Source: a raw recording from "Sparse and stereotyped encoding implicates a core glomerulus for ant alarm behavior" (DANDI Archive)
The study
The authors image odour-evoked calcium responses in the antennal lobe, the brain's first smell centre, of living clonal raider ants (Ooceraea biroi). They ask how alarm pheromones are represented across its glomeruli, and how alike this is between individuals. The collection covers alarm pheromones, general odorants and a paraffin oil control.

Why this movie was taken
It is one recording of many, not chosen for what it shows, so it may be uneventful. A worker 97-104 days into adulthood received the alarm pheromone 4-methyl-3-heptanone (48%) from 2.3 to 7.3 s. Olfactory sensory neurons express GCaMP6s (ObirOrco-QF2, 15xQUAS-GCaMP6s), which brightens as calcium rises; their axons end in the glomeruli. The right antennal lobe is shown; up is lateral, right is anterior, though the picture may be rotated or mirrored. Left: fluorescence, dim planes brightened. Right: rise over the first two volumes, black 0% or less to white +150%; falls are not shown, and movement or depth drift can cause speckle, patches or bright edges. Each frame is a maximum projection of 8 planes, 35-140 µm deep, so depth is lost. Sideways shifts were corrected per plane; bleaching was not. 40 frames, about 1.2 s apart, 0 to 47.18 s; 0.385 µm per pixel.

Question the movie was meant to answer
Does fluorescence in the antennal lobe change around the odour pulse, and if so where, when and for how long?

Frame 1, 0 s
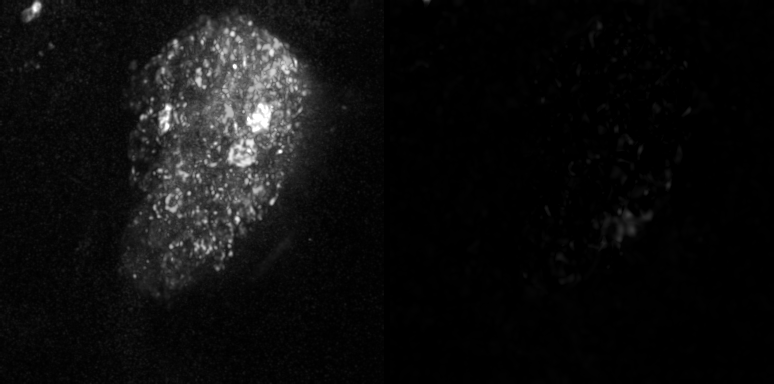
The antennal lobe is at rest here, about two seconds before the alarm pheromone arrives. The labelled structures are axon terminals of olfactory sensory neurons, whose cell bodies sit in the antenna. Each neuron typically expresses one odorant receptor that works with the co-receptor Orco as a cation channel, and axons sharing a receptor generally converge on the same glomerulus, of which this ant has roughly 500 (PMC11265976). Odorant binding depolarises the neuron, spikes travel down the antennal nerve, and calcium enters the terminals to trigger transmitter release onto projection and local neurons. GCaMP6s therefore reports the input to the lobe, not its output, and its slow decay will outlast brief firing.

The terminals pack the lobe with fine bright puncta, and a few compact clusters, probably individual glomeruli, stand out. Those may have higher resting calcium, more indicator or denser innervation; brightness alone cannot say. The rise map is almost empty, as it must be when this volume helps define the baseline. One faint patch near the presumed anteromedial margin means fluorescence there was higher now than in the next volume, perhaps from spontaneous firing or slight movement, but not from odour. The test is whether 4-methyl-3-heptanone recruits few glomeruli or many.

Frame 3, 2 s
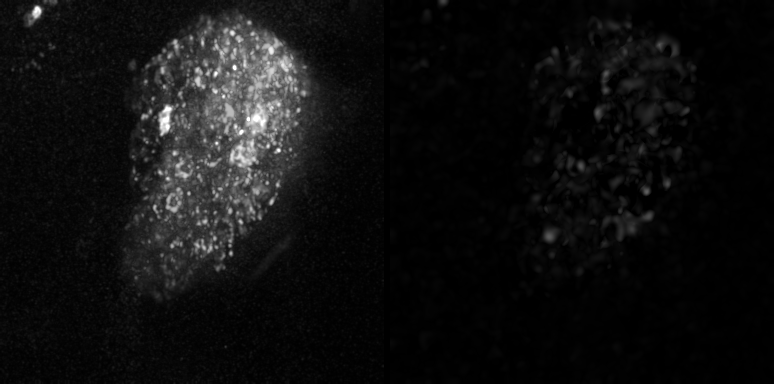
The lobe has just reached odour onset, and one small posteromedial spot is already beginning to rise, by about 40%, where the first two volumes showed almost nothing. This volume begins about 0.1 s after the valve opens and takes about a second to scan, so first input driven by 4-methyl-3-heptanone is just possible if the spot lies in planes scanned late; a single volume cannot prove it.

Elsewhere faint rises are scattered across the lobe as specks and arcs, which suggests slight movement. The brightest terminal cluster, on the presumed anterior side, dims over the first three volumes while keeping its outline, whereas its posterior counterpart brightens slightly. The terminals in general now lie more as they did at 0 s than at 1 s, so a depth shift does not easily explain the dimming. Receptor neurons there may have been firing before the odour and then quietened, letting terminal calcium fall.

The faint patch near the anteromedial margin seen at 0 s, weaker at 1 s, has returned. It was present before the odour, which fits spontaneous fluctuation or movement better than odour drive.

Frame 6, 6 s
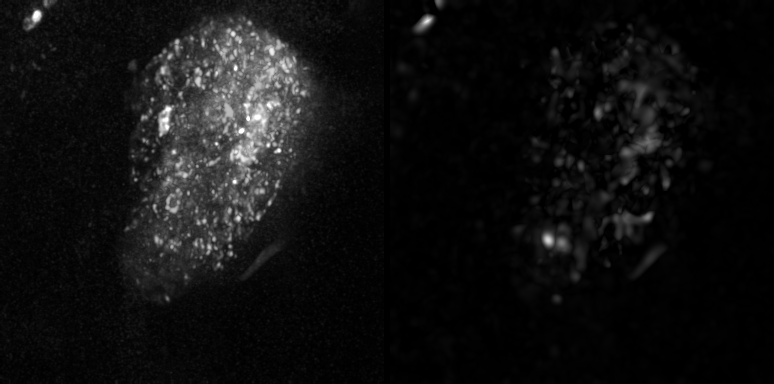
A compact spot in the presumed posteromedial lobe is now the best candidate for input driven by 4-methyl-3-heptanone. It was near zero in both volumes before the odour, began to rise in the volume at onset, and reached about 90% in the volume starting 1.3 s after onset. It stays high to 6 s, late in the pulse, when a weaker neighbour joins it. Its small, rounded, roughly glomerulus-sized shape fits terminals sharing one receptor, with calcium entry sustained by continued firing and smoothed by GCaMP6s. The terminals around it keep nearly the same arrangement from 2 to 4 s, so this step is hard to explain by depth drift.

A second, broader rise starts in the anterior lobe at about 5 s and roughly doubles by 6 s. That could be slower recruitment, but a strip and a bright body outside the lobe also brighten, so drift may contribute and its persistence must be watched. So far most of the lobe shows no strong, coherent response; what happens after the pulse will test both sites.

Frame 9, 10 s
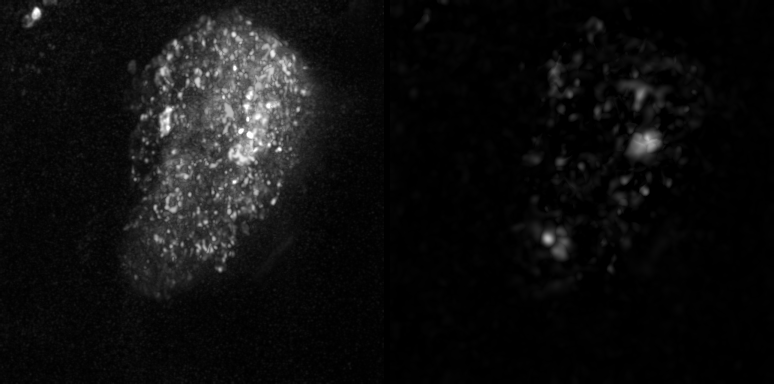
Calcium input now looks concentrated in two places, the posteromedial pair and a compact anterior site, rather than spread across the lobe. The anterior site, between two bright terminal clusters, condenses from the diffuse rise at 6 s. It reaches about 60% as the pulse ends at 7.3 s and levels off near 75% by 10 s, so most of its rise happens during the odour. It is slower than the posteromedial spot, perhaps because its receptor neurons are less sensitive to 4-methyl-3-heptanone. The small further rise after the pulse could reflect lingering vapour or the slow response of GCaMP6s. The patch could be one large glomerulus or a few adjoining ones; the projection cannot separate them.

The main posteromedial spot has eased only slightly since 6 s and its neighbour persists, so the expected fall is not yet clear. About 2.4 s after the pulse, slow clearance of odour or calcium could explain this.

The band near the anteromedial margin, already faintly present at 0 s, appears, vanishes, returns and vanishes again, which suggests movement. The anterior site's smooth growth does not follow that flicker, and the surrounding terminals keep their arrangement, so real calcium entry is the likelier cause there.

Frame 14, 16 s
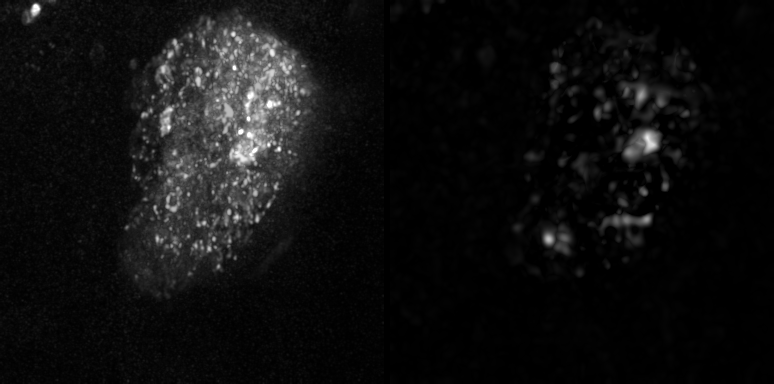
Neither candidate site has returned to baseline about 8 s after the pulse ended. The main posteromedial spot stays compact and has faded only slightly, and its neighbour is weaker than at 11 s. GCaMP6s decay alone would normally be largely over by now. Receptor neurons may therefore still be firing, perhaps because 4-methyl-3-heptanone, given at high concentration, lingers near the antenna or in its sensilla.

The anterior site plateaus near 75%, eases at 15 s, then brightens abruptly at 16 s, mostly in its anterior part. In that same volume the anteromedial band returns, having appeared at 12 to 13 s and vanished at 15 s, so movement may have contributed to the jump. Yet the terminals surrounding the site still lie much as they did at 7 to 12 s. A late gain in input is therefore also possible, and the site's persistence through volumes with and without the band favours real terminal calcium, though its exact amplitude is uncertain.

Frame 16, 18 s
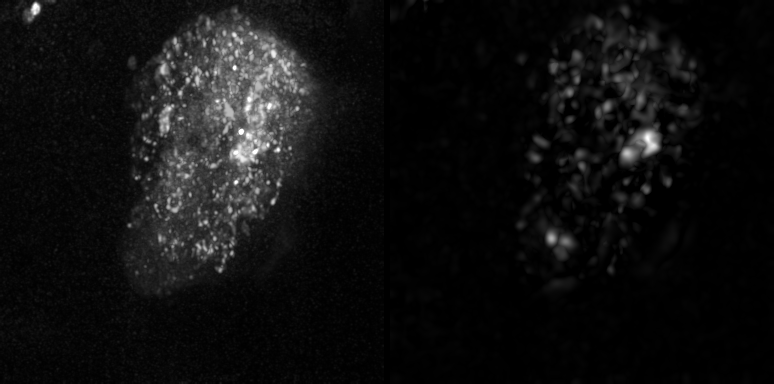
Both candidate inputs outlast the pulse by nearly 11 s, and the brain is also beginning to move. From 16 to 18 s, specks and short arcs spread across the whole lobe, the anteromedial band thins and then disappears, and the medial margin changes. Such fine, scattered change fits displaced terminals better than late recruitment of many receptor types.

The anterior site dips slightly at 17 s and reaches about 100% at 18 s without the band, while the terminals around it still keep most of their earlier arrangement, so part of this late growth is probably calcium. It now shows two parts beside a darker cleft, which might be neighbouring glomeruli or one glomerulus unevenly shifted.

The main posteromedial spot fades slightly while its neighbour holds or strengthens, so they look more alike. Lingering 4-methyl-3-heptanone could sustain firing at both sites, but their relative sizes are becoming less reliable as the lobe shifts.

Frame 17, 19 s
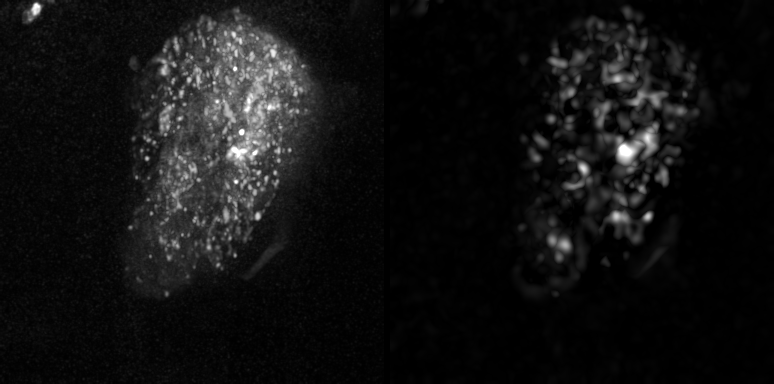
The brain has probably shifted in depth, and the antennal lobe shows no convincing new odour input about 12 s after the pulse. Terminal puncta are rearranged across the lobe, most clearly medially, where one clump gives way to others. Specks and arcs of apparent rise intensify almost everywhere, the anteromedial band returns and a faint rim outlines the medial margin. Firing in one set of receptor neurons would not redraw edges both inside and outside the neuropil. Muscle contraction or haemolymph pumping could, though neither is visible here.

Within the anterior site, the part posteromedial to the cleft brightens to the top of the scale while the other part dims. The posteromedial pair also reverses, its neighbour now exceeding the main spot. Such exchanges fit different glomerular layers entering the sampled planes better than fresh calcium entry. Both sites persist, so lingering odour-driven input remains possible, but its strength cannot be judged from this volume.

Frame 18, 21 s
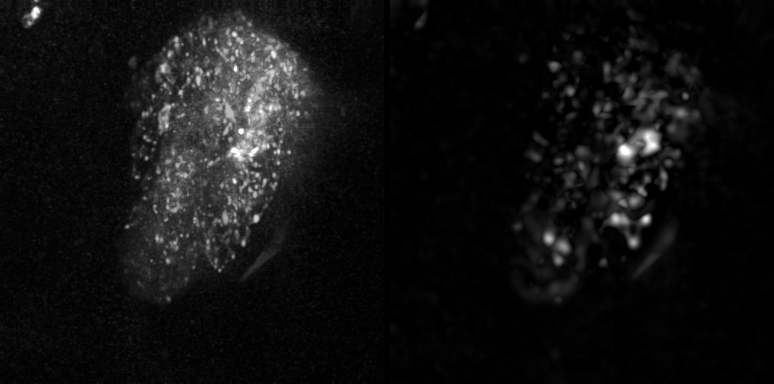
The receptor terminals at the anterior site may still hold elevated calcium about 13 s after the pulse, because both parts of the site stand out more clearly as the lobe-wide disturbance subsides. The specks and arcs weaken, most obviously in the lateral half, suggesting that part of the brain has moved back toward its starting depth. The part of the site beyond the cleft, which dimmed at 19 s, brightens again, while its partner stays bright but slightly smaller. The posteromedial pair also swings back, with the main spot again at least equal to its neighbour. These quick reversals support displacement as the cause of the exchanges at 19 s.

The recovery is incomplete: the anteromedial band persists and gains a medial branch, the medial rim spreads, and the strip outside the lobe remains raised. Lingering 4-methyl-3-heptanone could sustain firing at both candidate sites, but residual drift probably still inflates their signals.

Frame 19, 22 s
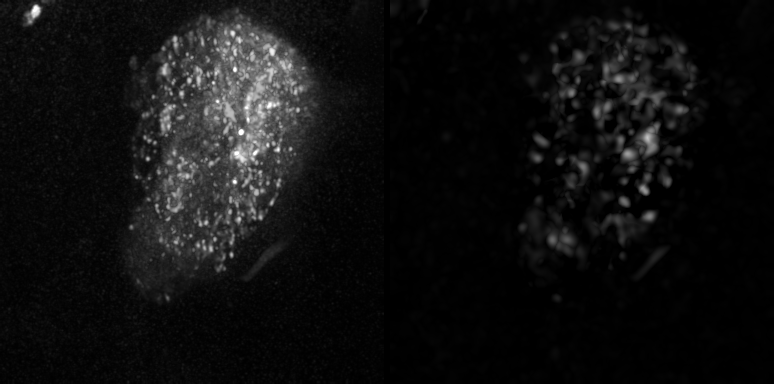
The brain has probably shifted in depth again, so the abrupt dimming of both candidate inputs, about 14 s after the pulse, cannot be read as receptor neurons falling silent. Both parts of the anterior site roughly halve within one volume, to about 60%, and the posteromedial pair fades to diffuse patches. Meanwhile puncta rearrange across the lobe, the anteromedial band loses its medial branch, the medial rim nearly vanishes, and structures outside the lobe change too.

The terminals now lie closer to their arrangement at 7 to 12 s than they did at 19 or 21 s, so this is mainly a return. The top-of-scale peaks of the anterior site at 19 and 21 s were therefore probably inflated by displacement, and 60%, not far below its earlier plateau, is nearer its true level. The return is not exact, since specks strengthen again laterally, and it may have carried the posteromedial terminals partly out of the sampled planes. The anterior site remains clearly above baseline, so input to it has probably lasted well beyond the pulse.

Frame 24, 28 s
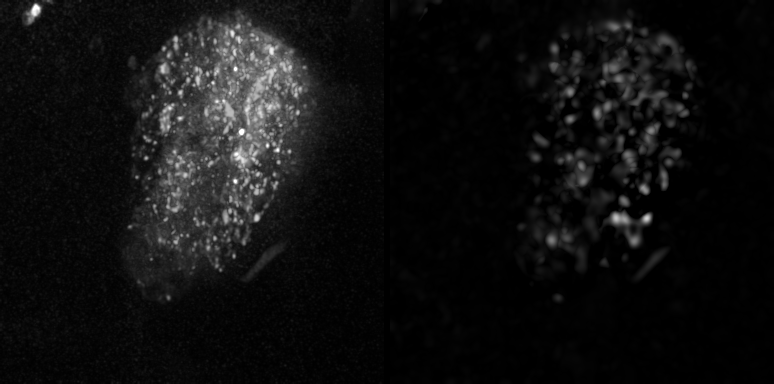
Input to the anterior site may at last be waning, about 20 s after the pulse, although the brain is still moving. Both parts rebound from their 22 s dip, and the posteromedial part reaches the top of the scale at 24 s, so that dip was not a lasting clearance of calcium. The site then weakens to about half by 27 s, when the terminals around it lie about as close to their early arrangement as at 22 s, and by 28 s it barely stands out from the surrounding specks. This stepwise loss fits falling terminal calcium as 4-methyl-3-heptanone clears and receptor neurons stop firing.

The posteromedial pair does not decline in parallel: its main spot recovers, is still compact and bright at 27 s, then dims at 28 s. In that last volume the anteromedial band surges and the strip outside the lobe brightens again, as it was at 22 s, so another shift probably exaggerates the final drop. The anterior site's decline therefore looks partly real, while a return of the posteromedial spot to baseline is not established.

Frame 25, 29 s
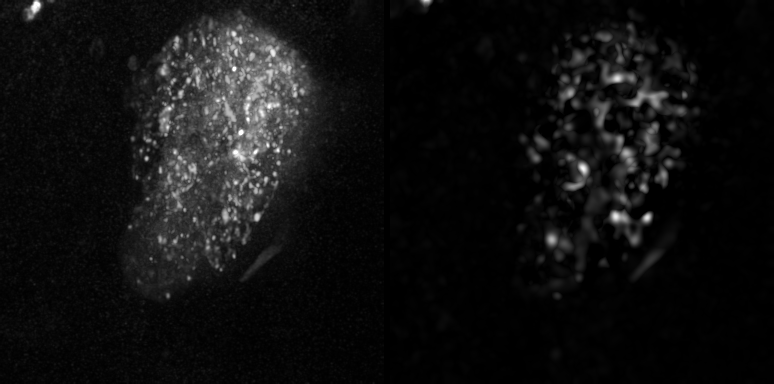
The brain has probably shifted in depth again, so the apparent rises at 29 s, about 22 s after the pulse, are poor evidence of new input. In one volume, scattered specks across the middle and lateral lobe give way to arcs and branching patches, including a sharp crescent around a dark core in the posterior half. The crescent was there at 19 s too, and the terminals as a whole have come back closely to their 19 s arrangement. The edges of glomeruli sliding through the sampled planes would produce such outlines; simultaneous firing in many receptor types would be less likely to.

That shared position allows a fair comparison. The two-part anterior site is partly visible again, but at only about half its 19 s strength, which supports a real fall in terminal calcium there between 19 and 29 s. The main posteromedial spot becomes bright and compact again while the anteromedial band stays strong, so its 28 s dip was probably not calcium clearance. Prolonged firing to lingering 4-methyl-3-heptanone remains possible posteromedially.

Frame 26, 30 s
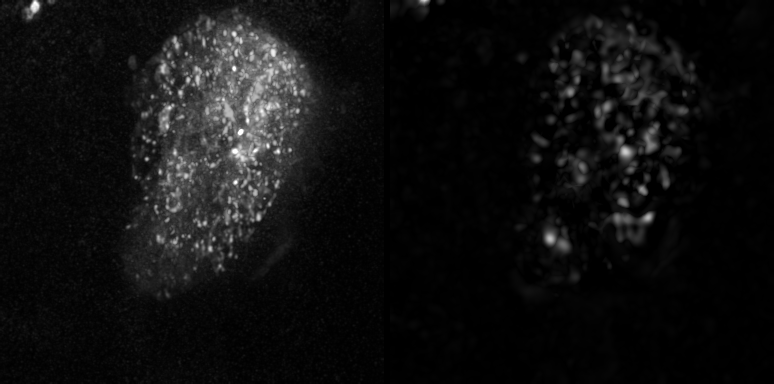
The brain has probably moved partly back in depth, because the rises I attributed to shifting glomerular edges at 29 s have mostly gone by 30 s, about 23 s after the pulse. The sharp posterior crescent breaks down into a faint patch, the branched anterior patches dim, and the strip outside the lobe fades with them. Loss of rises both inside and outside the neuropil within one volume fits movement better than many receptor neurons falling silent together. The return is incomplete, since the anteromedial band persists, though weaker, and terminal puncta are again rearranged.

The posteromedial pair does not follow this decline: its main spot stays bright and compact while its neighbour strengthens, which keeps prolonged terminal calcium there possible. A compact rise in the central lobe brightens too. It is the posteromedial part of the anterior site, at the same place where it peaked at 19 and 24 s, while the part beyond the cleft stays at about half its earlier level. It lies on a bright terminal cluster, so a small shift could exaggerate it, but the site evidently still holds some raised calcium rather than receiving new input.

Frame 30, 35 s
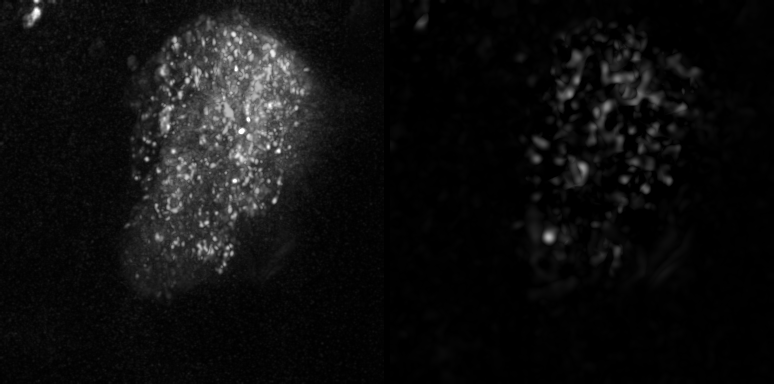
The anterior site has now all but returned to baseline, about 28 s after the pulse. Its posteromedial part, the compact central rise of 30 s, stays high at 31 s, falls at 33 s, partly returns at 34 s and is gone at 35 s, while the part beyond the cleft fades steadily from about half strength to little above the background. The terminals around the site lie almost as they did at 10 to 18 s, when it was bright, so this is probably a real fall in calcium as its receptor neurons fall silent.

The main posteromedial spot still looks like a lasting input. It stays compact through nearly every rearrangement, dimming briefly at 34 s and sharpening again by 35 s. Its neighbour fades at 33 s, returns at 34 s and is gone at 35 s, so the two probably do not share one calcium response. GCaMP6s decay cannot explain such persistence; the receptor neurons could still be firing to residual 4-methyl-3-heptanone or spontaneously.

Movement continues elsewhere. The anteromedial band strengthens at 33 s and vanishes within one volume, medial puncta form a new clump by 35 s, and a curved posterior rise sharpens.

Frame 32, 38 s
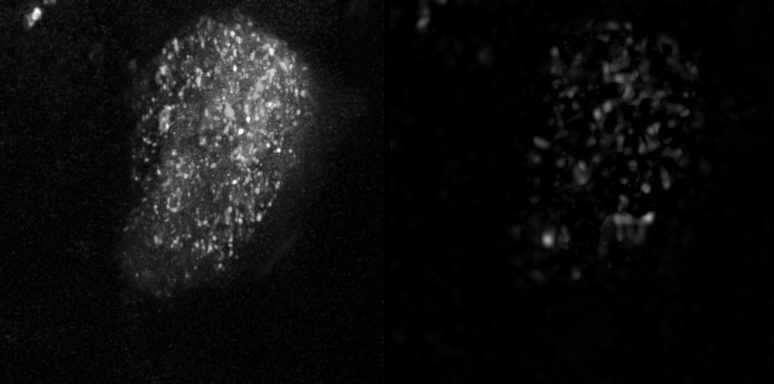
The lobe's anteromedial edge has probably moved back through the sampled planes, and no new odour input is evident about 30 s after the pulse. At 35 s the terminals left a dark notch along that edge. By 36 s terminals fill it, the anteromedial band reappears there, and the neighbouring medial clump starts to break up, a change that continues to 38 s. This is the clearest sign so far that the band marks displaced neuropil rather than calcium entry. The strip outside the lobe sharpens at 36 s and fades at 38 s, again independently of any glomerulus.

The main posteromedial spot stays compact, only slightly weaker at about 65 to 75%, while its neighbour returns only faintly. The terminals around it now lie much as they did before and just after the pulse, so a lasting displacement is an unlikely cause; its receptor neurons are probably still firing, to residual odour or spontaneously. At the same depth the anterior site stays near baseline, so the two inputs end at different times. The curved posterior rise dims by 36 s and stays weaker, so its sharpening at 35 s was probably glomerular edges shifting.

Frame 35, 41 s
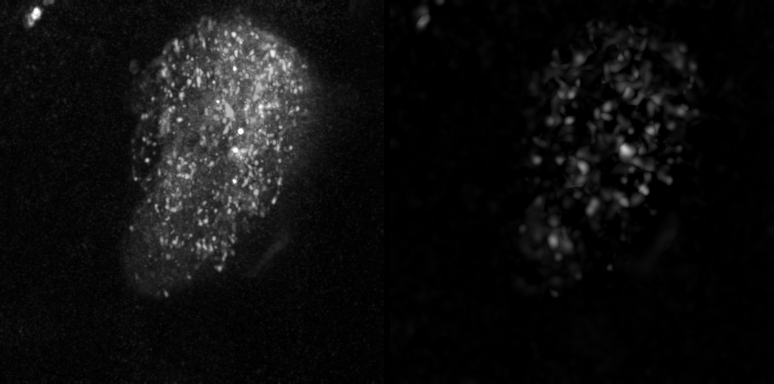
The brain probably held nearly still from 38 to 40 s and then jumped in depth, so the lobe-wide rises at 41 s, about 34 s after the pulse, are unlikely to be new odour input. During the quiet stretch, terminals and rise patches kept almost the same pattern, the main posteromedial spot and anteromedial band stayed bright together, and the anterior site stayed near baseline. By 41 s the dark notch reopens along the anteromedial edge and the band vanishes with it, repeating in reverse the link I described at 38 s.

In that same volume, the main posteromedial spot dims, moves slightly anteriorly and sits within a broad faint rise, so its visible size depends partly on which terminals lie in the sampled planes. A compact central rise also appears on a bright terminal cluster. It is the posteromedial part of the anterior site, brightening again without its partner beyond the cleft. Spontaneous firing could cause that, but its timing favours displacement.

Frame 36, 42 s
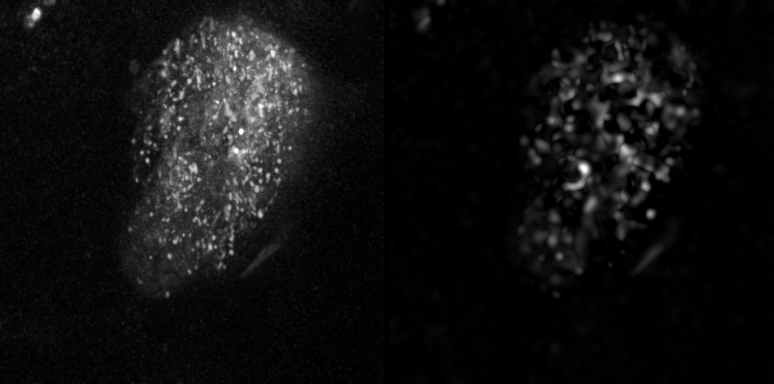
The brain has probably shifted in depth again, further in the direction of the 41 s jump, and the strong rises at 42 s, about 35 s after the pulse, are unlikely to be new odour input. A sharp crescent around a dark core forms in the posterior half within one volume, resembling those at 19 and 29 s. The strip outside the lobe sharpens with it, and the two also faded together at 30 s. That shared behaviour points to glomerular edges re-entering the sampled planes rather than calcium entering one set of terminals. Branched lateral patches strengthen around other dark gaps, while the bright central terminal clusters lose parts.

The compact central rise from 41 s, at the posteromedial part of the anterior site, holds its strength but becomes less distinct among the new patches, and its partner beyond the cleft stays low, so it gives little support for renewed firing. The main posteromedial spot nearly dissolves into faint specks. Falling calcium could contribute, but its terminals have probably slid largely out of the sampled planes, so this volume cannot test lasting 4-methyl-3-heptanone input there.

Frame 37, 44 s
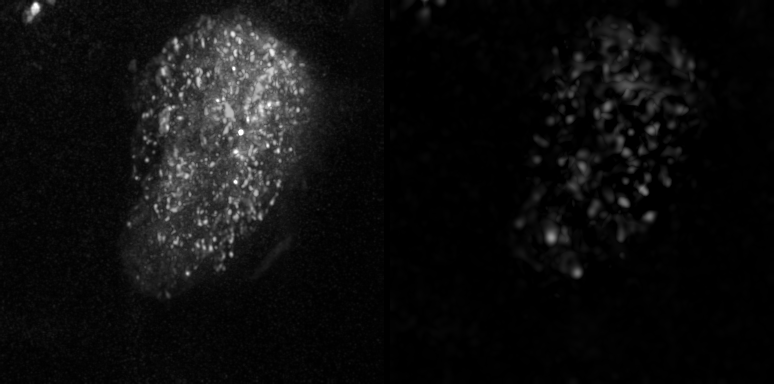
The brain has probably moved back towards an earlier depth, taking most of the 42 s rises with it, so no new odour input is evident about 36 s after the pulse. Within one volume the posterior crescent breaks into soft patches, the branched lateral rises dim and the strip outside the lobe nearly fades. Crescent and strip have often changed together in this way, although the strip also sharpened without a crescent at 21 and 31 s. Terminal puncta also rearrange, with a smooth patch strengthening in the central lobe while the bright spots beside it shrink.

The main posteromedial spot returns, compact and again among the strongest rises, so its brief loss was probably displacement: a glomerulus with raised calcium would vanish on leaving the sampled planes. The terminals around it are again close to their arrangement soon after the pulse, and the spot has most of its earlier strength, which favours input that has truly lasted. The anterior site, in contrast, drops back to a weak rise. A small rise at the medial margin appears with the spot, probably from the same movement.

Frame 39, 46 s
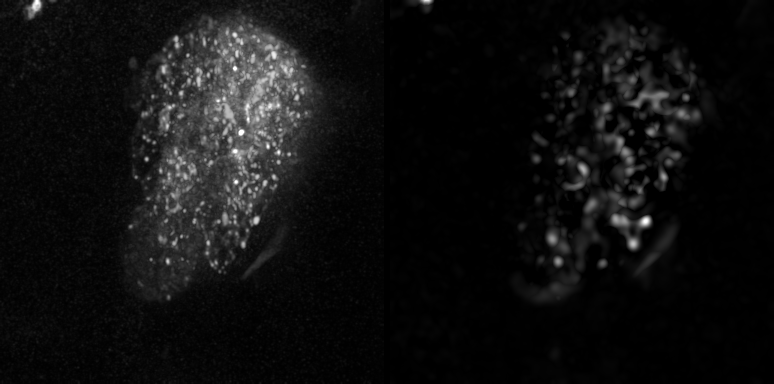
The brain has probably shifted in depth again, over two volumes, so the rises at 46 s, about 39 s after the pulse, are unlikely to be new odour input. At 45 s the anteromedial band returns and the strip outside the lobe reappears faintly. By 46 s the band and its medial branch form a bright three-part cluster, as at 21, 28 to 29 and 33 s, the strip is sharp, and the posterior crescent has re-formed with it. The terminals themselves are rearranged: a ring of puncta, perhaps outlining a glomerulus, now borders a dark notch on the medial side, and a soft rim lines the medial margin. Calcium entry could brighten the cluster but would not redraw these boundaries.

The main posteromedial spot stays compact at 45 s and dims only moderately at 46 s, while a smaller spot medial to it strengthens. The medial-margin rise from 44 s is nearly gone by 45 s, as expected of displacement. The spot's strength at 45 s, nearly that of the pulse itself, keeps lasting 4-methyl-3-heptanone input or spontaneous firing there plausible.

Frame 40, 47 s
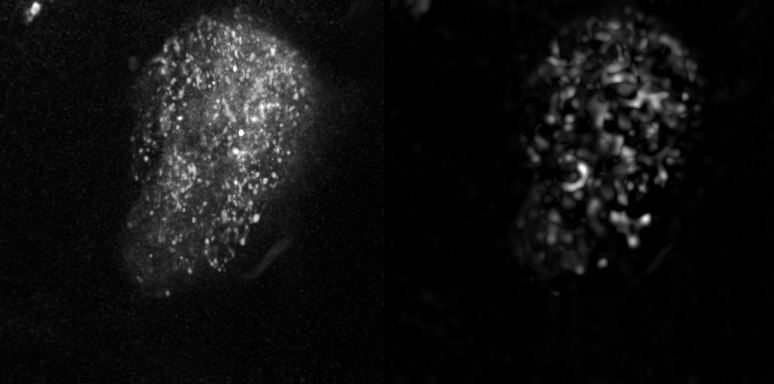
The brain has probably moved further in depth, so the recording ends, about 40 s after the pulse, without showing clear new odour input. The posterior crescent sharpens to near the top of the scale and arcs strengthen across the lateral lobe, while the soft rim at the medial margin disappears and medial terminals rearrange. The main posteromedial spot breaks into faint patches, as it did beside a strong crescent at 42 s, so its visibility depends at least partly on depth. The posteromedial part of the anterior site brightens again without its partner, as in earlier displaced volumes.

The strip outside the lobe broadens and its rise nearly fades while the crescent grows, so displacement probably differs between regions. The three-part anteromedial cluster persists, slightly dimmer.

Overall, the early anterior and posteromedial rises remain the best candidates for sparse 4-methyl-3-heptanone input. Volumes in which the terminals lay as they did early suggest that the anterior input faded between about 25 and 35 s and that the posteromedial one lasted to about 45 s, but movement leaves their sizes uncertain.

